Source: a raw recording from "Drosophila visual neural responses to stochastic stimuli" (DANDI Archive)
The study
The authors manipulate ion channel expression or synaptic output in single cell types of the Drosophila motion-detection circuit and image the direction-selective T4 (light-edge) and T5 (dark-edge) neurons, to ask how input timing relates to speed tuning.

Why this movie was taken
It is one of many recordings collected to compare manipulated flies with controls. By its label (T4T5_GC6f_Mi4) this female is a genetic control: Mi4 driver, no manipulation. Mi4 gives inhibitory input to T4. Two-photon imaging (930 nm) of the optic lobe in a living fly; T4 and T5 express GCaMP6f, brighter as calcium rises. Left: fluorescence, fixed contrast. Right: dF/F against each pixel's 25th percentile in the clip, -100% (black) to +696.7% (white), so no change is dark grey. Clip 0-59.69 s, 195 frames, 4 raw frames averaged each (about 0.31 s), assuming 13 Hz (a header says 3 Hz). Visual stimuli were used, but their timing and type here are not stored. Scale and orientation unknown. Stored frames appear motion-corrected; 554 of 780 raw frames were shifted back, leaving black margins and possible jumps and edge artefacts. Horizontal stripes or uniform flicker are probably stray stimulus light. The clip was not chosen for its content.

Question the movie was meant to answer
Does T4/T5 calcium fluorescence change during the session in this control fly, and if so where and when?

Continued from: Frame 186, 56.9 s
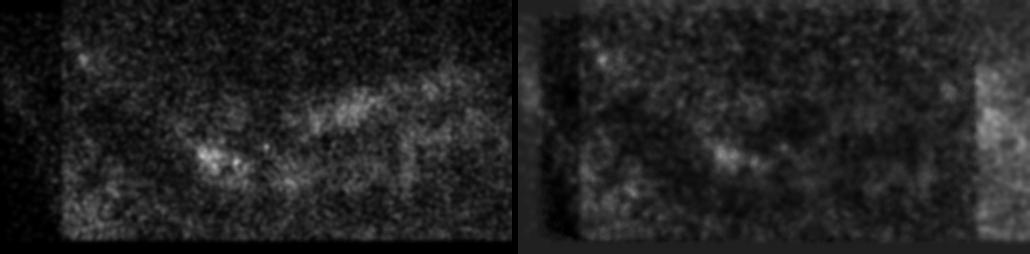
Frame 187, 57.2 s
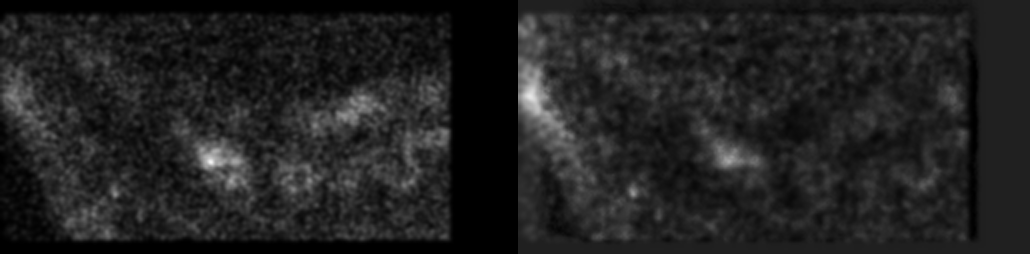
T4/T5 neurites at the near end of the lower band sustain and strengthen their calcium response. Over about 0.3 s, the GCaMP6f cluster gains a brighter core in raw fluorescence, rising by roughly a third, and stays clearly raised in dF/F, while one small flanking punctum disappears. The cluster and the upper band hold their positions despite a large change in the motion-corrected field, so real calcium entry is more likely than lateral displacement, although a depth change remains possible. A farther lower-band patch looks sharper in raw signal but has no clear dF/F rise, so recruitment of its neighbours is not established and no direction can be read yet.

The curved outer band comes back into view as the blank margin retreats. Its upper part is about three times brighter in raw signal than when the same stretch was in view at 46-49 s, so it is probably responding along with the lower band and is not explained by a low pixel baseline alone. It was also bright during the responses at 32.6 and 35.1-35.4 s. It is separate from the oblique path of the first waves and may be another neuropil in which neurites with matching receptive fields are active. A punctum near its inner end recurs at a familiar place and need not be a new response. The far-end dF/F strip vanishes as that edge goes blank, as before.

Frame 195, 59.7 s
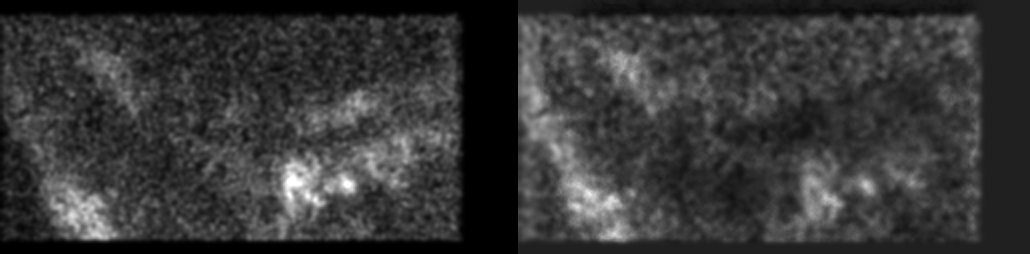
The T4/T5 calcium response advances along the lower band, settling the direction I could not read at 57.2 s. The starting cluster stays bright through 58.5 s, weakens at 58.8 s and is back to baseline by 59.1 s. Its neighbour first gains GCaMP6f signal at 57.5 s, builds to 58.8 s, then surges at 59.1 s and peaks at saturation at 59.4 s. By 59.7 s it is dimmer, while a punctum farther along stands out, perhaps another terminal. The upper band keeps its place without a matching rise, so lateral displacement is a poor explanation, although a depth change could add to the surge. The direction matches the first two waves, so a moving edge exciting retinotopic neighbours is again probable.

The curved outer band responds in parallel. Its upper part is brightest at 57.2-57.5 s, the middle by 58.5 s, and its inner end more than doubles in raw signal to 59.1-59.4 s. A sweep along a second, separate structure at the same time supports one stimulus crossing a shared visual map.

At 59.4-59.7 s the outer end of the oblique path, where the first wave began, also brightens in raw fluorescence and dF/F. This could be the start of another response. Diffuse light has been rising again since about 57.5 s, and the clip ends before these responses decay.

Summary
T4 and T5 neurons compare signals from neighbouring points in space and signal edge motion as calcium, which GCaMP6f reports. Mi4 inhibition, unmanipulated here, helps shape T4 timing. The neurites mostly rest near baseline, in two oblique bands that are probably adjacent lobula plate layers; the lower one continues into an oblique outer path. Local responses interrupt this rest. At 10.8-12.9 s calcium travels inward along the path into the lower band, and at 23.4-25.5 s a weaker wave repeats this. At 32.0-33.5 s the junction of path and band responds. At 34.2-36.0 s activity sweeps outward in both layers. At 46.2-48.3 s a very strong upper-band response again spreads outward. From 56.6 s activity moves along the lower band, with a parallel sweep in a separate curved band at the outer edge, and the oblique path starts to brighten at 59.4 s. Moving edges crossing retinotopic neighbours would probably produce these sequences.

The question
Yes: fluorescence changes in brief local episodes against a quiet background. The clearest are 10.8-12.9 s (path to lower band), 23.4-25.5 s (same neurites), 32.0-33.5 s (junction), 34.2-35.7 s (both layers), 46.2-48.3 s (upper band and beyond) and 56.6-59.7 s (lower and outer bands). Each is visible in raw fluorescence and keeps its order after the tissue is aligned. Upper-band puncta at 14-15, 18.5 and 22.2 s are less certain. Diffuse light rises at about 9-13, 33-38 and from 57.5 s and falls at 20-25 and 46-50 s. Four other flies show nearly the same cycle (correlation 0.81-0.95), so it is probably stimulus light. The main responses fall around these changes, sometimes starting up to about a second before the light visibly rises, while steady stretches are mostly quiet. Far-end dF/F strips, as at 33.5 and 43.1 s, are artefacts. Depth changes cannot be excluded. Edge direction is not stored, so the clip cannot establish direction selectivity, speed tuning or Mi4's contribution.

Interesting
1. Travelling responses go inward along the lower layer (10.8-12.9, 23.4-25.5, 57.5-59.7 s) and outward along the upper layer (34.2-35.7, 46.2-48.3 s). This could mean layers with opposite preferred directions. Confidence is high for the spread, low for the layers, because the lower layer also took part in the outward sweep at 34-36 s. Test with timed edges in four directions and subtype-specific drivers.

2. The lower layer is recruited inward while light rises (11 s) and while it falls (24 s), and the upper layer outward in both cases (35, 47 s). T4 may dominate when the scene brightens and T5 when it darkens, since both end in the same layers. Confidence is moderate for the timing, low for the cell types. Test with T4-only and T5-only GCaMP.

3. The curved outer band brightens along with the lower band at 32.6, 35 and 57-59 s. It could be T4 or T5 neurites in a neighbouring neuropil responding to the same edge. Confidence is moderate for the activity, low for the identity. Test with a wider field and an anatomical stack.

